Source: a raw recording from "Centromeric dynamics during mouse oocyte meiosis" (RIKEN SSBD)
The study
The collection holds confocal time-lapses of mouse oocytes in meiosis, made to follow SUMO, PIAS ligases, Sgo2 and PP2A at centromeres, and centromeric cohesion.

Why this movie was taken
It is one of several recordings of oocytes expressing Sgo2-SunTag, not chosen for what it shows. Left panel: fluorescence, with Sgo2-SunTag in green and H2B-mCherry (chromosomes) in magenta; overlap looks white. SunTag is generally a peptide array that recruits many fluorescent antibody fragments, so unbound fragments may add diffuse green. Right panel: transmitted light, middle plane only. No drug or other treatment is stated. There are 141 frames, about 2.1 min apart, from 0 to 293.9 min; the meiotic stage at the first frame is not recorded. Each panel is 30 µm wide (0.085 µm per pixel), less than a whole oocyte. Fluorescence is a maximum projection of 10 planes 2.5 µm apart, so depth is lost and objects at different heights can overlap. Images are smoothed, gamma 0.8, with fixed contrast per channel; bleaching is uncorrected, so slow dimming is ambiguous. Jumps of the whole field are probably microscope re-centring.

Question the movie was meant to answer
Where is Sgo2 relative to the chromosomes, and do its signal and the chromosome arrangement change over time?

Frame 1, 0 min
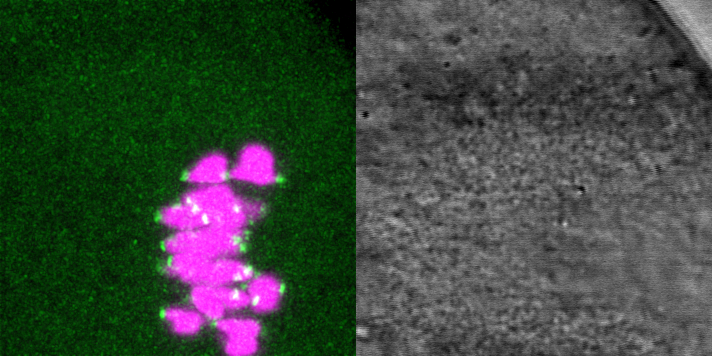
Mouse oocytes enter meiosis I with 20 bivalents, each a pair of homologues joined by crossovers and by cohesin along their arms. Mouse centromeres lie almost at the chromosome ends, so a bivalent under tension points one centromere pair toward each spindle pole. From other work, separase cuts arm cohesin at anaphase I, while Sgo2 recruits PP2A to keep centromeric Rec8 dephosphorylated and resistant to cleavage, so sister chromatids stay together until meiosis II. The recording asks whether Sgo2 keeps its place as the chromosomes rearrange.

The chromosomes are now gathered into a band, and Sgo2-SunTag sits in compact spots, many capping the tips on its two opposite long sides. That fits bi-oriented bivalents in late prometaphase or metaphase I, with the spindle axis running across the band; in metaphase II, sister centromeres would more likely lie close together near the plate's middle. Spots over the chromatin may be centromeres at other depths, flattened by projection. Congression looks incomplete or loose, since a few bivalents stand somewhat apart at the ends. The weak cytoplasmic haze is probably soluble Sgo2 or unbound antibody fragments. Smoother cytoplasm beside the chromosomes in transmitted light may be spindle excluding organelles, and the nearest visible cell edge lies about 10 µm from the chromosomes in this projection.

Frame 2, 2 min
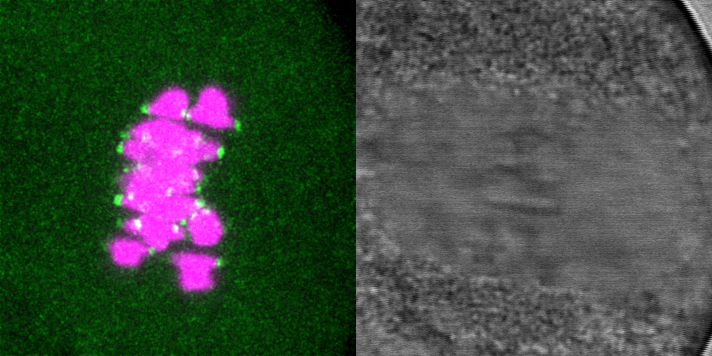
The bivalents keep the same order and broad outline across these two minutes, with no segregation. Their shared displacement fits re-centring, probably in depth too, since the cortex outline does not move with them and a bivalent that was faint at one flank is now bright with a distinct Sgo2-SunTag cap. Caps that appear or vanish, including the one lost from the outer side of the rounded bivalent, therefore cannot be read as Sgo2 loading or removal.

The new plane reveals a broad organelle-poor zone between granular cytoplasm, almost certainly the spindle, with faint chromosome bars at its centre, which the earlier plane probably largely missed. It extends across the chromosome band and nearly to the cortex on one side, supporting the axis inferred from the Sgo2-capped tips. Kinetochore fibres pulling homologous centromeres oppositely, with arm cohesion resisting, would hold this arrangement; neither microtubules nor cohesin is labelled here.

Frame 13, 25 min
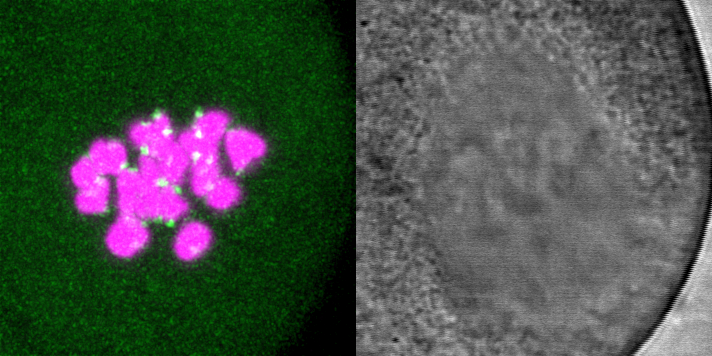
The spindle swings round over these 23 minutes, carrying its bivalents with it. The organelle-poor zone turns gradually by roughly 55°, and the chromosome band turns with it, so the two stay locked together. Forces on the spindle from cortical or cytoplasmic actin could do this. A roll of the whole oocyte in this plane would carry the nearby cortex round the chromosomes by the same angle, but the cortex stays on the same flank and shifts by only about 20°, so most of the turn belongs to the spindle. An axis that began by pointing toward that cortex therefore ends oblique to it, and the chromosomes come perhaps 2–3 µm nearer the cell edge.

The spindle probably also tips in depth. Its clear zone looks shorter and rounder, and the compact band opens into separate rounded bivalents with gaps, as expected when a plate is seen more face-on. Some real loosening of the plate remains possible. The homologues have not parted into two groups, so this is not anaphase I.

Sgo2-SunTag remains in discrete spots throughout. It still marks both sides of the plate at 21 min, but by 25 min many spots lie over chromatin, which fits centromeres viewed nearer the pole-to-pole axis better than Sgo2 redistributing along chromosome arms.

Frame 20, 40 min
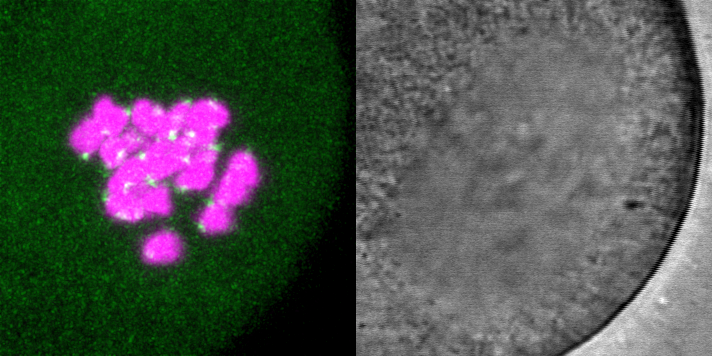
The spindle keeps turning until about 36 min, then holds its new angle, and its bivalents turn with it. The long axis of the organelle-poor zone swings by 40 to 50°, nearly all before 36 min. The outlying bivalents circle the main group in the same sense, by a smaller angle of about 30°, and stop at about the same time. The cortex meanwhile keeps nearly the same direction from the chromosomes, shifting by only 10–15°, so the spindle is turning inside the oocyte and an in-plane roll of the whole cell explains little of it. The spindle's long axis now lies roughly parallel to the nearest cortex, an unusual attitude because spindles usually approach it pole first [PMC6168559].

The bivalents also shift relative to one another. One previously separate bivalent closes up against the main group, two at the cortical flank come to lie end to end, and one stays apart. Several now lie elongated along the spindle axis, as expected if kinetochore pulling is opposed by arm cohesion, though changing tilt could contribute.

Homologues have not segregated. Sgo2-SunTag remains punctate, and the flicker of single spots fits changing depth and orientation, so it gives no evidence of Sgo2 loss.

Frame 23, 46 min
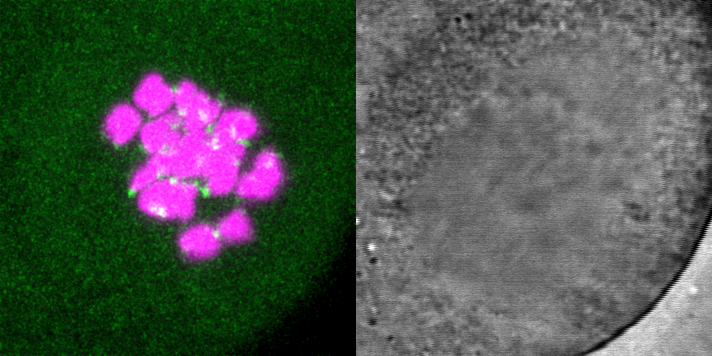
The bivalents keep shuffling within a spindle whose rotation has largely paused. The long axis of the clear zone and the placement of outlying bivalents change little beyond a common shift. The small bivalent at the cortical flank leaves the larger one it lay against and meets the previously isolated bivalent, so the earlier end-to-end contact was not a lasting link.

On the opposite flank, a two-lobed mass resolves into two rounded bodies between 44 and 46 min. Each is about as large as other single bivalents, so two neighbours separating, or being seen from a new angle, is more likely than homologues losing cohesion. No wider separation accompanies it, so this is not anaphase I.

From 44 min, one bivalent tapers to a point capped by Sgo2-SunTag, roughly along the spindle axis, probably its centromere under kinetochore pull. Sgo2 otherwise stays punctate.

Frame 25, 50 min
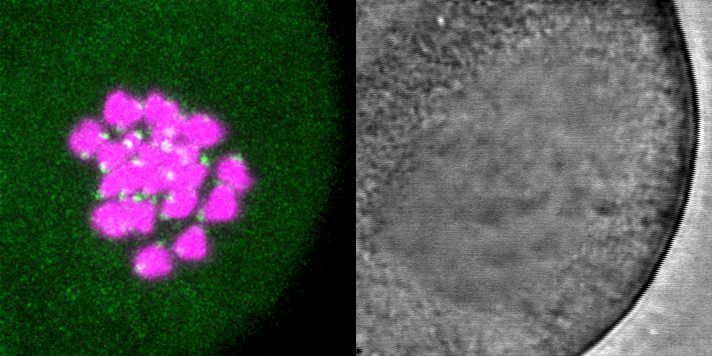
The spindle holds its orientation while its bivalents keep jostling, and nothing separates poleward as it would in anaphase I. At the cortical flank, the larger mass resolves into two bodies by 48 min, and a gap opens between the small bivalent and its recent partner, so that contact was transient too. Each new body is about bivalent-sized, favouring neighbours moving apart or seen from a new angle; their outward Sgo2-SunTag caps mean that one bivalent coming apart cannot be strictly excluded. The pair that resolved at 44–46 min has hardly moved further apart, which supports separate bivalents there.

One of that pair, the outermost bivalent, now shows Sgo2-SunTag spots near opposite ends, about 2.5 µm apart and roughly along the spindle's long axis. That fits homologous centromeres pulled toward opposite poles, although one spot could belong to a neighbour. Other spots line the gaps and tapered tips between bivalents. Their sharper appearance accompanies a shift of the field, probably also in depth, so it does not show new Sgo2 recruitment.

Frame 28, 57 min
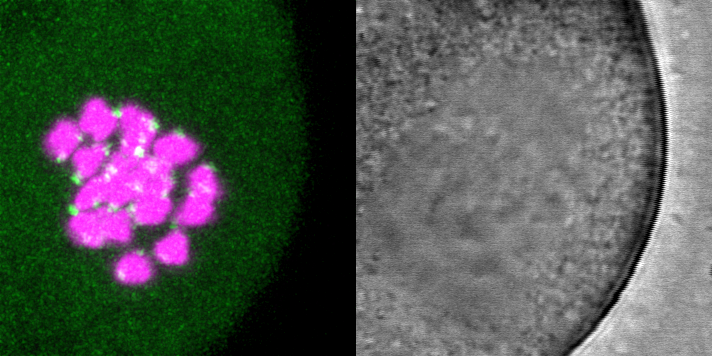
The bivalents stay in loose, mobile prometaphase-like order, with no separation into two groups. At the cortical flank, the two bodies that came apart by 50 min are back in broad contact by 52 min and remain so. Such reversal weakens the idea of homologues coming apart, since cleaved cohesin would not rejoin them, and favours neighbouring bivalents jostling or a changing view. The two outlying bivalents also meet, then part again by 57 min.

Several central bivalents lie elongated and roughly parallel to the spindle's long axis, clearest at 52 min. Sgo2-SunTag caps tapered tips on one poleward side, two of them recognisable from 52 to 57 min, and other caps lie on the opposite side. This fits homologous centromeres pulled toward opposite poles while arm cohesion resists, although individual pairs cannot be traced through the projection.

Chromosomes and cortex shift together, keeping about the same separation, so this is re-centring rather than spindle migration.

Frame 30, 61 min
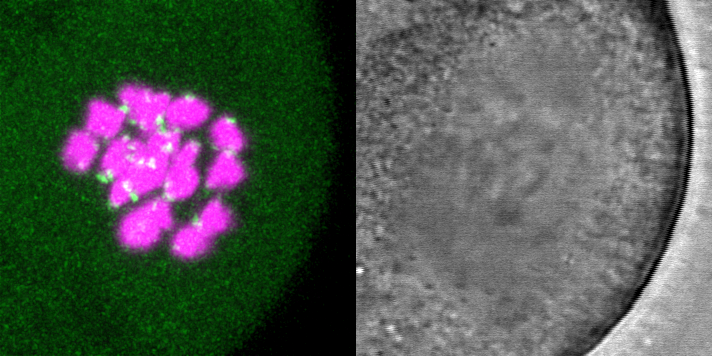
The bivalents move round together again after their pause, this time opposite to the earlier swing. Outlying bivalents on three sides circle the group's centre in the same sense, by roughly 20° in four minutes and about equally in each step. Such shared motion is more than random jostling. The spindle does not clearly turn with them: the clear zone's long axis steepens by only about 5°, no more than its usual wavering, and the cortex keeps its direction. The set of bivalents therefore probably shifts round within the spindle, or the spindle rolls or tips about its own axis, rather than the spindle swinging in the plane as before; a roll of the whole oocyte in this plane is unlikely.

Bivalents also rearrange within the group. The two outliers meet again, while the cortical-flank pair narrows to a small contact by 59 min. The upper member of that pair now has Sgo2-SunTag near both ends, nearly 3 µm apart, as expected of a whole bivalent with its homologous centromeres pulled oppositely, though the spot at the junction could be its neighbour's. By 61 min an elongated bivalent stands clearer of the central group, perhaps partly through tilt. Sgo2 stays punctate and homologues have not segregated.

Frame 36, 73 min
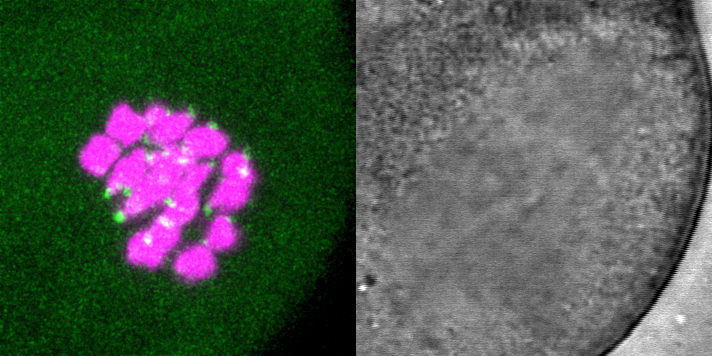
The bivalents stop circling as they did up to 61 min and fall into more parallel order. The outlying bivalents at the lower flank hardly circle further and others drift back only slightly, so the earlier movement was another short episode. Between about 65 and 71 min, several central bivalents come to lie as slanting bars along the long axis of the clear zone. Bi-orientation under kinetochore pull, resisted by arm cohesion, would do this, but a spindle tilting flatter would also make bivalents look longer.

Sgo2-SunTag increasingly marks tapered poleward tips on one side, with a cap at an opposite tip clearest at 71 min. These caps lie over 8 µm apart, too far for a typical single bivalent, so the bars probably include overlapping neighbours. Likewise, the long body formed by 69 min is probably two bivalents in contact.

The cortical-flank pair rejoins broadly by 65 min, while another pair merges at 69 min and parts by 71. These contacts remain changeable, and homologues have not segregated.

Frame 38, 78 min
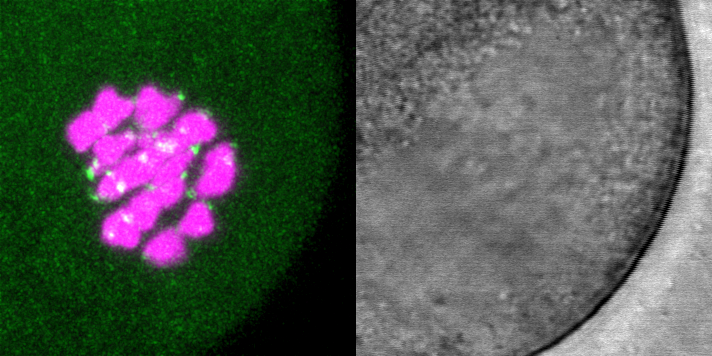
The bivalents keep their bi-oriented arrangement, and Sgo2-SunTag now marks both poleward sides more evenly. The central bars still lie parallel and retain caps at their inner tips. On the cortex-facing side, one tip cap is clear by 76 min and a second by 78 min, as expected if homologous centromeres are pulled toward opposite poles. A change of depth at 78 min, suggested by altered cytoplasmic detail, could also bring out such caps and may explain why one inner tip looks blunter, so this is not evidence of Sgo2 recruitment or of changing tension.

The group turns slightly, probably by under 10° and mostly after 76 min: its outer members circle together and the bars slant less steeply. Contacts still change. Two outlying bivalents come into broad contact, and the two-lobed cortical-flank body becomes a smooth oval, probably through overlap in depth. The long lower body shows notches, supporting several touching bivalents. Homologues have not segregated.

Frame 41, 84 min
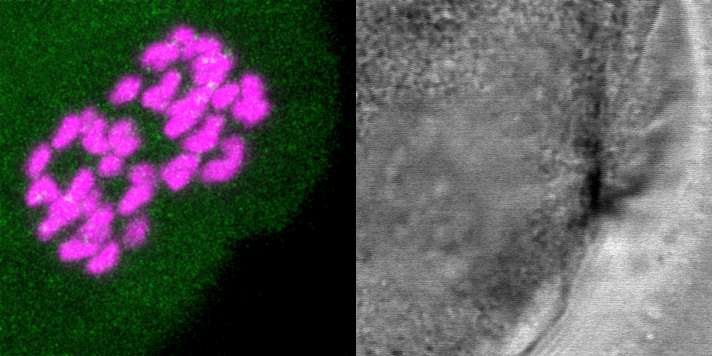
The oocyte enters anaphase I. The bivalents stretch into long parallel bars at 80 min, part into smaller bodies in two sets by 82, and by 84 form two groups roughly 11 µm apart, one deep and one nearer the cortex. Separase has probably cut arm cohesin, letting kinetochore fibres and spindle elongation part the homologues. The segregation axis broadly matches the bars, confirming the earlier inference of bi-orientation, and it is strongly oblique to the nearest cortex. Some bodies look bent or two-lobed, fitting dyads whose sisters remain joined near the centromere.

Sgo2-SunTag does not vanish at the first parting. At 82 min many bright spots remain, concentrated toward the poleward side of both separating sets, as expected of centromeres leading, but they are dimmer than at 80. By 84 min only about a dozen weak spots are left. Chromatin and the cytoplasmic haze stay bright, so bleaching or lost focus is an unlikely explanation. Sgo2 is therefore still at centromeres as the homologues part and drops away over the next few minutes; whether faint residual Sgo2 still shields Rec8 cannot be seen.

The cortex, smooth at 82 min, is deeply notched beside the outer group at 84, and the cytoplasm bulges past the notch, probably actomyosin furrowing for the first polar body. From other work, oocytes whose spindle is not perpendicular to the cortex furrow unusually early in anaphase [PMC6168559], which fits so prompt a notch.

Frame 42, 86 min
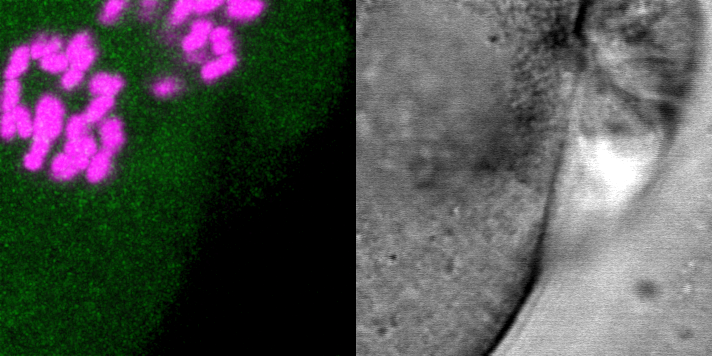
Anaphase I continues, with the oocyte pulling the two dyad groups further apart. The cytoplasm between most of their facing members widens from about 1 µm to roughly 5 µm, probably through spindle elongation together with kinetochore-fibre shortening. The field has jumped and the outer group is cut off, so its true distance cannot be measured. A dim dyad trails in the gap on the outer group's side. It is probably the one that lay at that group's inner edge at 84 min and is now moving out more slowly, though depth may explain its dimness. Another body at the field's edge may also trail.

The furrow appears to deepen. A rounder bulge stands beside the outer group, and a dim wedge now cuts into the cytoplasmic fluorescence between it and the oocyte, as expected of polar body formation. A new focal plane could exaggerate this, and abscission is not visible.

Sgo2-SunTag shows no convincing centromeric spots while its haze persists, which supports its release or fall below detection after anaphase onset.

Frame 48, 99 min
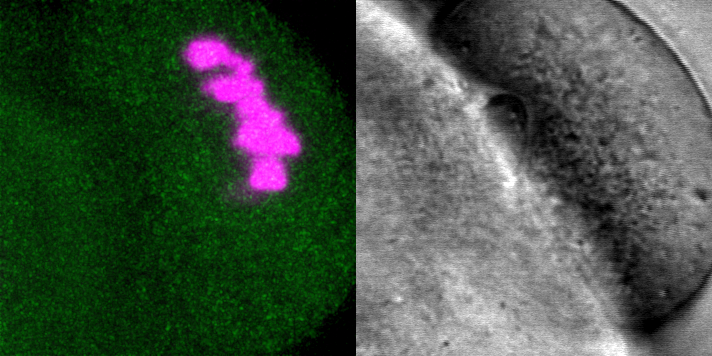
The oocyte completes the separation of its dyad sets and forms the first polar body, passing from late anaphase into probable telophase I. The sets' approximate centres move from about 15 µm apart at 88 min to about 24 µm at 94, then separate more slowly, suggesting that most spindle elongation is over. No dyad remains obvious in the gap from 92 min, so the trailing one has probably caught up, although much of the outer set was then dim and may have lain partly outside the imaged depth.

In the oocyte, the dyads close from a hollow ring into a tighter cluster by 94 min. The polar body rounds up, then spreads against the oocyte along a long boundary, fitting a narrowing furrow; whether a cytoplasmic bridge remains cannot be seen.

By 99 min re-centring has excluded the oocyte's set, so the compact 14 µm band is the polar body's. Even on these bright chromosomes, Sgo2-SunTag forms no distinct centromeric spots despite its persistent haze, strengthening the case for its loss from centromeres.

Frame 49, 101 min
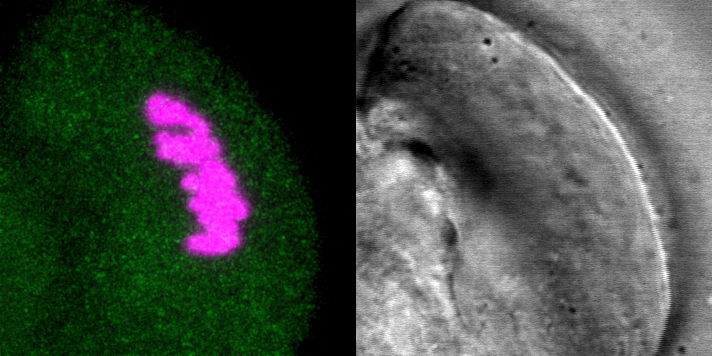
The dyads in the polar body hold together as a compact band, still about 14 µm long and roughly 5 µm from the outer cortex, so poleward movement has probably largely ended there. The band now has a smoother outer face, while a forked end, a small knob and a foot project inward toward the oocyte. Mouse centromeres sit near chromosome ends, so this fits dyads led outward by their centromeres with their arms trailing, although no Sgo2-SunTag spots mark those centromeres to confirm it. Part of the change is probably a shift in depth: the upper cleft was already present at 99 min, and the foot appears where a dim chromatin haze lay.

The cytoplasmic boundary between polar body and oocyte now looks curved and broken rather than long and straight, again probably a different plane. It shows neither furrow regression nor completed abscission. Sgo2-SunTag stays diffuse, with no sign of return to the chromosomes.

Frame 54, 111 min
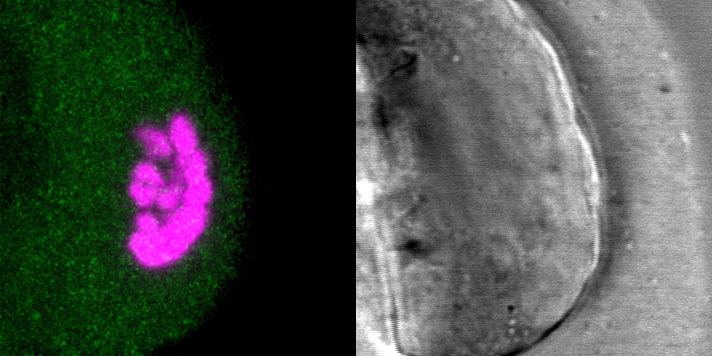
The polar body's dyads probably turn as a set while staying individually condensed, now that poleward travel is nearly over. The band keeps its 13–14 µm length, but steadily broadens from about 4–5 to 7 µm as it bends into a crescent. Inner bodies separate from it, one of them dim-centred, with gaps between. A ring or cup of dyads tilting from edge-on would open this way, though real rearrangement could add to it. The inward knobs I read at 101 min as trailing arms may therefore be whole dyads on the ring's far side. No smooth, expanded nucleus forms.

The set ends nearer the outer cortex, about 2–3 µm away, mostly by 105 min, although changing depth makes this uncertain. From 109 min a straight boundary appears at the polar body's lower inner margin, probably against the oocyte; completed abscission cannot be judged.

Sgo2-SunTag stays diffuse. Pale speckles on the dimmer dyads are no stronger than the haze, so Sgo2 has not visibly returned.

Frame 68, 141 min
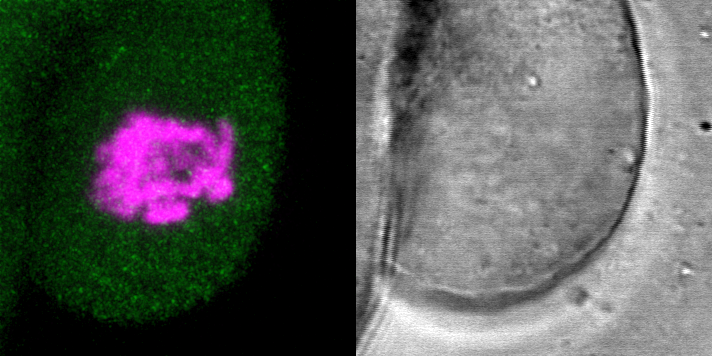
The polar body's dyads turn as one set, and probably begin to lose their sharply individual form. The set's long axis, marked by a dense end and a dim, hooked dyad opposite, swings steadily by roughly 60–70° between 111 and 136 min. It also opens toward a ring around a dim centre, about 12 by 9.5 µm at 141, supporting the earlier idea of a tilting ring. Turning of the whole polar body would look the same.

Dyad outlines, still crisp at 115–122 min, become blurred and patchy by 136–141. Early decondensation is possible, but overlap and defocus could contribute, and no smooth nucleus forms.

From 122 min a continuous cytoplasm-poor strip separates polar body from oocyte in this view, fitting advanced cytokinesis, though a bridge at another depth could remain. The chromosomes now lie about 4 µm from the outer cortex.

Sgo2-SunTag shows only occasional pale specks near haze level over the dim chromatin, not convincing centromeric return. The oocyte's own set is out of view, so its meiosis II Sgo2 cannot be judged.

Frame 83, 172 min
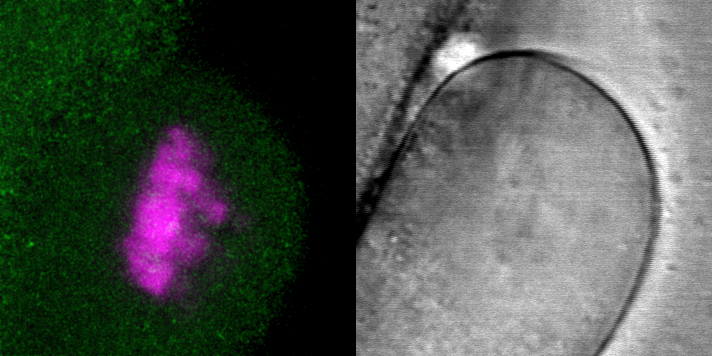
The polar body's dyads turn from a view of the ring's face back to its edge, still holding together as one set. Two arms bordering the same gap swing together by perhaps 40–50°, mostly between 147 and 155 min. The dim centre then fills in by 162–168 min, and the set narrows to a band about 14–15 µm long, close to its 99 min length. This supports a tilting ring over spreading dyads, although some real compaction is possible.

Lobes are fairly distinct at 162 min and the band is blurred but compact at 172, with no nucleus; this weakens my suggestion of early decondensation. The nearest dyad now lies about 6 µm from the outer cortex, so the set may have drifted inward.

The polar body's inner surface, folded at 147–151 min, looks smooth by 168, possibly because the plane changed; abscission still cannot be judged. Sgo2-SunTag gives only a faint pale patch over the densest chromatin, without centromeric spots, probably overlapping haze. Its haze is weaker here than in the neighbouring oocyte, which could partly reflect thickness.

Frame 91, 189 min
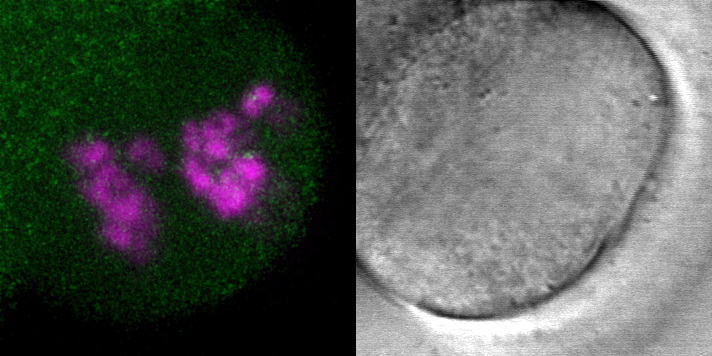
The polar body's single chromosome set opens into two groups, without clear evidence that sister chromatids have divided. The compact band widens, loosens and shows more protruding arms between 174 and 183 min. By 187 min two groups of similar length, each about 10 µm, face each other, with centres roughly 8 µm apart, increasing to 9–10 µm at 189. The step is fairly fast and could come from a polar-body spindle pulling on the set, or from layers stacked in depth tilting apart; neither spindle nor cohesin is labelled.

An anaphase II-like split is possible but weakly supported. The groups are ragged rather than two matching plates, one carries clearly less chromatin signal than the other, a body lies apart from the outer group, and no new furrow appears between them. The dimmer group probably lies at a different depth, so its low signal cannot settle whether the chromosomes were shared equally. Overlap with the oocyte's own set is less likely, because both groups emerge from the one band.

A few Sgo2-SunTag specks lie on outer edges and an outlying body at 189 min, just above the haze. They may be centromeric Sgo2 becoming visible again. Sgo2 fell away from the chromosomes at anaphase I in this oocyte, so its appearance now argues further against reading this step as a normal anaphase.

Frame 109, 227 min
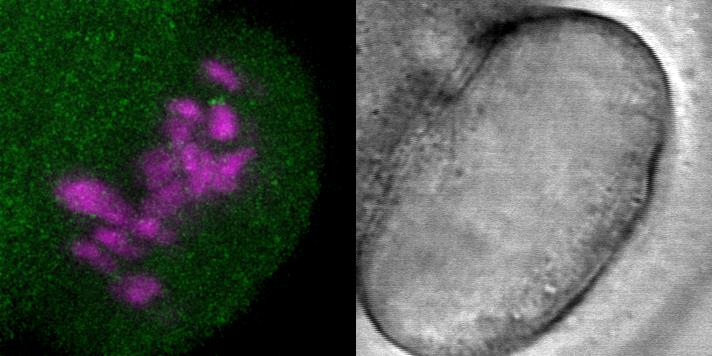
The polar body's chromosomes scatter and mix instead of completing a division. The two groups stay about 8–9 µm apart at 195 min, then break into rods by 202. They meet in an arc at 208 and form one loose array by 220, stretching to about 20 µm by 227. A disordered spindle with poorly attached chromosomes is the likelier cause, though none is labelled. Fewer than about 20 bodies can be told apart at once, and some look V-shaped or paired, so the set fits dyads with sisters still joined rather than 40 free chromatids; overlap could hide a few separated sisters.

Sgo2-SunTag now marks rod tips and junctions clearly above the haze, notably the outlying rod's inner end at 195 min, then small clusters through 214–220. Mouse centromeres lie there. The chromosomes were brighter at 99–120 min yet carried almost no spots, so Sgo2 has probably returned rather than persisted unseen. From other work, endogenous Sgo2 is likewise displaced at meiosis I exit and recruited again on the way into metaphase II [PMC12436617].

At 208 min, a continuous membrane outline encloses the set, making oocyte chromosomes unlikely contributors and supporting advanced cytokinesis. The dimming at 227 min may reflect depth.

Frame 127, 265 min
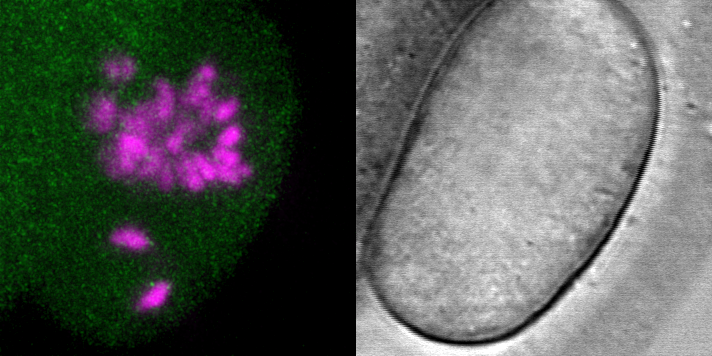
The polar body's chromosomes remain condensed and mobile, and the scattered set gathers again without dividing. Separate rods wander until about 252 min, some reaching 246–252 min positions near the outer cortex. By 258 min most form a ring about 14 µm across, several rods pointing outward around a sparse centre. By 265 min they crowd into a denser cluster, while two rods lie apart toward one end of the polar body. A prometaphase-like spindle that captures chromosomes but cannot hold them stably aligned would explain this, though tilt may create part of the ring and its filling. Rods cannot be followed individually at these speeds.

Sgo2-SunTag marks a few rod tips above the haze, clearest at 233–246 min, and faintly both separated rods at 265. This supports some centromeric Sgo2 on chromosomes that may still be dyads, but most show none.

The chromatin brightens again after 227 min, supporting depth as the cause of that dimming. A continuous double boundary from 239 min strengthens the case for advanced cytokinesis; no nucleus forms.

